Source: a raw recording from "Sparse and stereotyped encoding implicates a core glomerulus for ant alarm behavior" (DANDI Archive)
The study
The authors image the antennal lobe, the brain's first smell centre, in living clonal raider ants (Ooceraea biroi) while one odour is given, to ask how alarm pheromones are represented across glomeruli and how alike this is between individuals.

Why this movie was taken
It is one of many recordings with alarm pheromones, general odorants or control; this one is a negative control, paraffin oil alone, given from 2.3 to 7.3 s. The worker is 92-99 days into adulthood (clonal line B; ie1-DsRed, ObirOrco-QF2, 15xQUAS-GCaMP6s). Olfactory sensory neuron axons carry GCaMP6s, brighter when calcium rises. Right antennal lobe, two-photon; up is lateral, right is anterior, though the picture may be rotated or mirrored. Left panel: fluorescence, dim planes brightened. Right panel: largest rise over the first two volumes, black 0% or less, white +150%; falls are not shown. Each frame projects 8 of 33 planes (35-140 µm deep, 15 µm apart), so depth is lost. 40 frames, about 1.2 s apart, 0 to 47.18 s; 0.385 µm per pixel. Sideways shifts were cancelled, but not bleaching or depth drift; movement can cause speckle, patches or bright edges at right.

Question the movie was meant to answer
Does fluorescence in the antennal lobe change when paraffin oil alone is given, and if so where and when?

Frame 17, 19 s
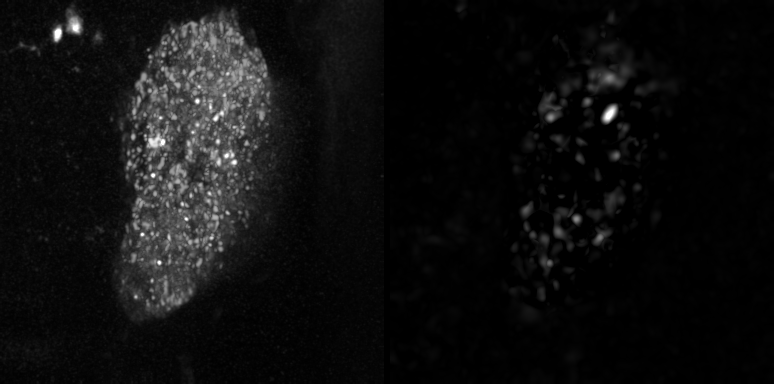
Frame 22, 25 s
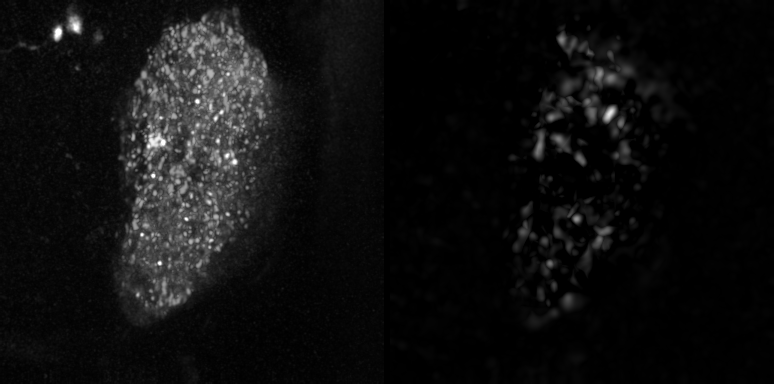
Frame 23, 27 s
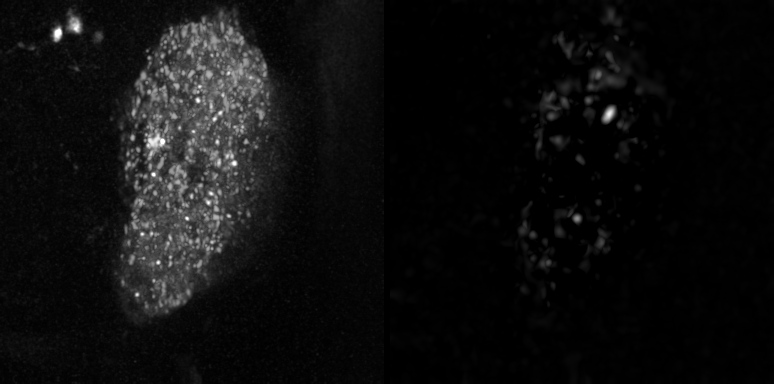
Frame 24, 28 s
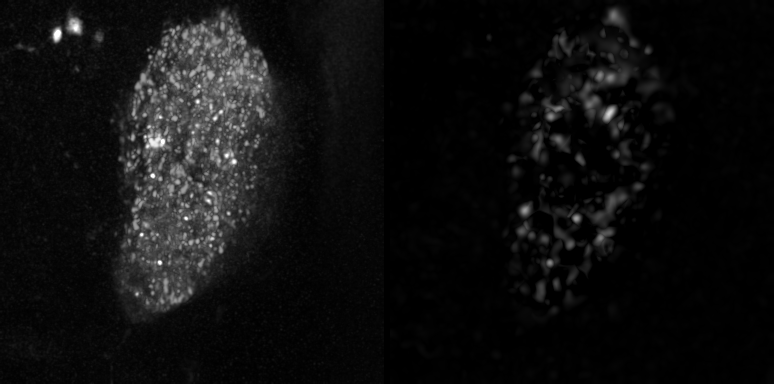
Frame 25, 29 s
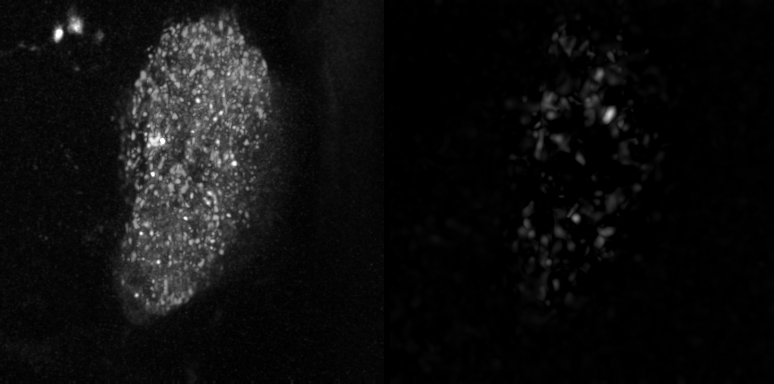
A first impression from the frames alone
Abrupt, isolated, slowly fading rise with no stimulus, possibly spontaneous activity in part of one glomerulus. Seen: a sharply bounded patch goes from little or nothing at 18 s to about +150% at 19 s, the strongest rise of the movie. Two bright GCaMP6s spots match it. It keeps its place and elongated outline through shifts at 25 and 28 s and the quiet volumes at 27 and 29 s, then fades to about half by 31-33 s. Most other rises wax and wane with the lobe. Known: GCaMP6s alone usually decays in a second or a few, so a fade of about 12 s needs continued activity or slow calcium clearance. Inference: a burst with slow decline in terminals of one receptor type, resembling odour-evoked rises in this ant but starting about 12 s after the odour. Its small size raises the possibility that only a subset of a glomerulus's axons fired. A saturated map and a local depth change are the main cautions.

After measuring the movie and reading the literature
Ant smell-nerve spots brighten with no odour
In one recording of a live adult ant given only odourless oil, two tiny neighbouring spots among its smell-nerve endings brightened abruptly 12 s after the oil stopped, stayed bright for about 11 s and faded; similar late brightenings were seen in 2 of 5 other recordings, and calcium rising without an odour is the likeliest but untested cause.

What is missing comes first. The claim needs all 33 raw planes with summed 3-D fluorescence, repeats at the same site, and a nerve cut. None could be done. The movie is a projection of 8 planes 15 µm apart, with dim planes brightened and the largest rise among planes shown, so a structure sliding in from an unseen plane could in principle produce a new spot.

What is seen: two spots about 2 µm wide and 3.3 µm apart, among olfactory sensory axon endings, were dark until 18.1 s and three to four times brighter at 19.4 s, 12 s after the paraffin oil ended. They stayed bright for about 11 s and were nearly gone by 47 s. This is one event in one movie, and the strongest late onset in six movies. The first reader's observation stands, except that two neighbouring spots also brightened, starting gradually from frames 13-14.

Depth is the main rival. Against it, frames 14 and 17 share the same surround (0.84-0.87) with the spots dark in one and bright in the other, as do frames 15 and 23 (0.88). The spots also held steady for ten volumes of jitter. For it, the 16-17 step had the fourth-lowest consecutive correlation of 39, the neighbours ramped, and part of the fall coincides with the most displaced volumes.

Does it recur? In 2 of 5 other movies a similar late event appears at another site: at 36.3 s in this ant and at 24.2 s in a second ant given paraffin oil. Both are weaker, and the first takes about three volumes to rise. One movie is ambiguous, one has none, one moves too much. Abrupt losses as large as these repeats occur in rec_16002165, so the repeats alone prove little. The search backwards in time finds fewer events, but at a looser threshold the difference is only 23 to 13.

The first reader's inference of continued firing is not supported: odour-evoked signals in this ant fade as slowly. Nor does size show that only part of a glomerulus was active, since the smallest odour-evoked patch was equally small.

Best reading, about 70%: calcium rose without an odour in a few axonal swellings. Natural firing and laser or dissection stress cannot be told apart. The nearest paper opened, in abstract only, reports spontaneous transients in these neurons in pupae of this species. What remains new is the adult stage and the small scale. The source paper could not be read.

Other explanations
1. Depth or local tissue shift bringing a bright structure into a sampled plane: about 17%. For: planes 15 µm apart; depth flicker in this ant (paired spots in rec_15992067); neighbours ramping from frame 13; low 16-17 correlation; sharper loss at displaced volumes. Against: matched dark/bright surround; ten steady bright volumes through continuing jitter. The surround in a projection may come from other planes, so this is not excluded.
2. Delayed response to paraffin oil, valve, airflow or stray odour: about 7%. For: follows the stimulus in the same recording. Against: 12 s after offset; the other late events come at 24.2 and 36.3 s at other sites; nothing at the registered site in rec_15992067 (registration 0.55). Registration of rec_15992397 was poor (0.36), so that one is uninformative.
3. Drifting debris or blood cell, noise, saturation or splicing: about 5%. It does not travel, is two-spot and fades in place; clipping in three volumes only.
4. Within the best explanation, CAUSE unknown: natural firing, or a calcium plateau in axons stressed by laser or dissection. Nothing here separates them.
The slow fade is not evidence for continued firing: four odour-evoked patches in this ant fitted tau 13.9, 15.3, 31.5 and 52 s against 14.3 s here (fits on a partly clipped, drifting map, so approximate).

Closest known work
Nearest opened: PMC13733831 (abstract only available): spontaneous calcium transients in developing olfactory sensory neurons of this same species with GCaMP6s; early ones uncorrelated across cells, later ones longer, then synchronous. Same: species, neuron class, indicator, no odour. Differs: pupae, not adults; here a few spots among axon endings in the adult lobe. What is left as new: the adult stage and the small spatial scale, from one strong event and two weaker ones.
PMC11265976 (opened, passages): same preparation in adults; odour maps, constant baseline; no spontaneous events in the passages read.
PMC8270923 (opened, passages): Xenopus tadpole ORNs fire spontaneously, but their terminals scarcely show distinct calcium events and are homogeneous within a glomerulus except under some stimulation. Differs: discrete small events without stimulus, in an insect.
PMC5960692 (opened, passages): Drosophila ORN axons, prolonged post-odour calcium; odour-evoked and glomerular.
PMC10299490 (not opened; abstract): honeybee antennal lobe, links between glomeruli without odour; not single axon spots.
PMC10616905 (not opened; abstract): bouton-to-bouton differences in Drosophila Kenyon cells; different neurons.

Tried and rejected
- Saturation: three volumes clip; the left panel rises too.
- Whole-lobe brightness or bleaching: ring and lobe means unchanged at onset.
- Lateral shift: local registration needs 0.5 px or less.
- 'Fade needs continued activity': rejected; odour-evoked half-fades in this ant are 9.7-20.6 s.
- Full isolation: weakened by neighbouring spots.
- 'Part of one glomerulus': not settled by size; odour-evoked patches measured 16, 24, 54 and 89 µm² against 16 µm².
- ON/OFF asymmetry as proof: weak. Still movies, after frame 12: stricter threshold 5 ON spots at 3-4 sites against 2 OFF (one is this event's own ending); looser threshold 23 ON against 13 OFF. The moving movie gave 10 ON and 3 OFF, 18 and 20 when looser. With the stimulus period included, rec_16002165 gave 3 OFF and 0 ON.
- rec_15994872 frame 8 (lobe-wide rise) and rec_15993684 from frame 21 (blinking): rejected as movement.
- Same-site recurrence in this ant's other movies: none seen; one registration was too poor to count.

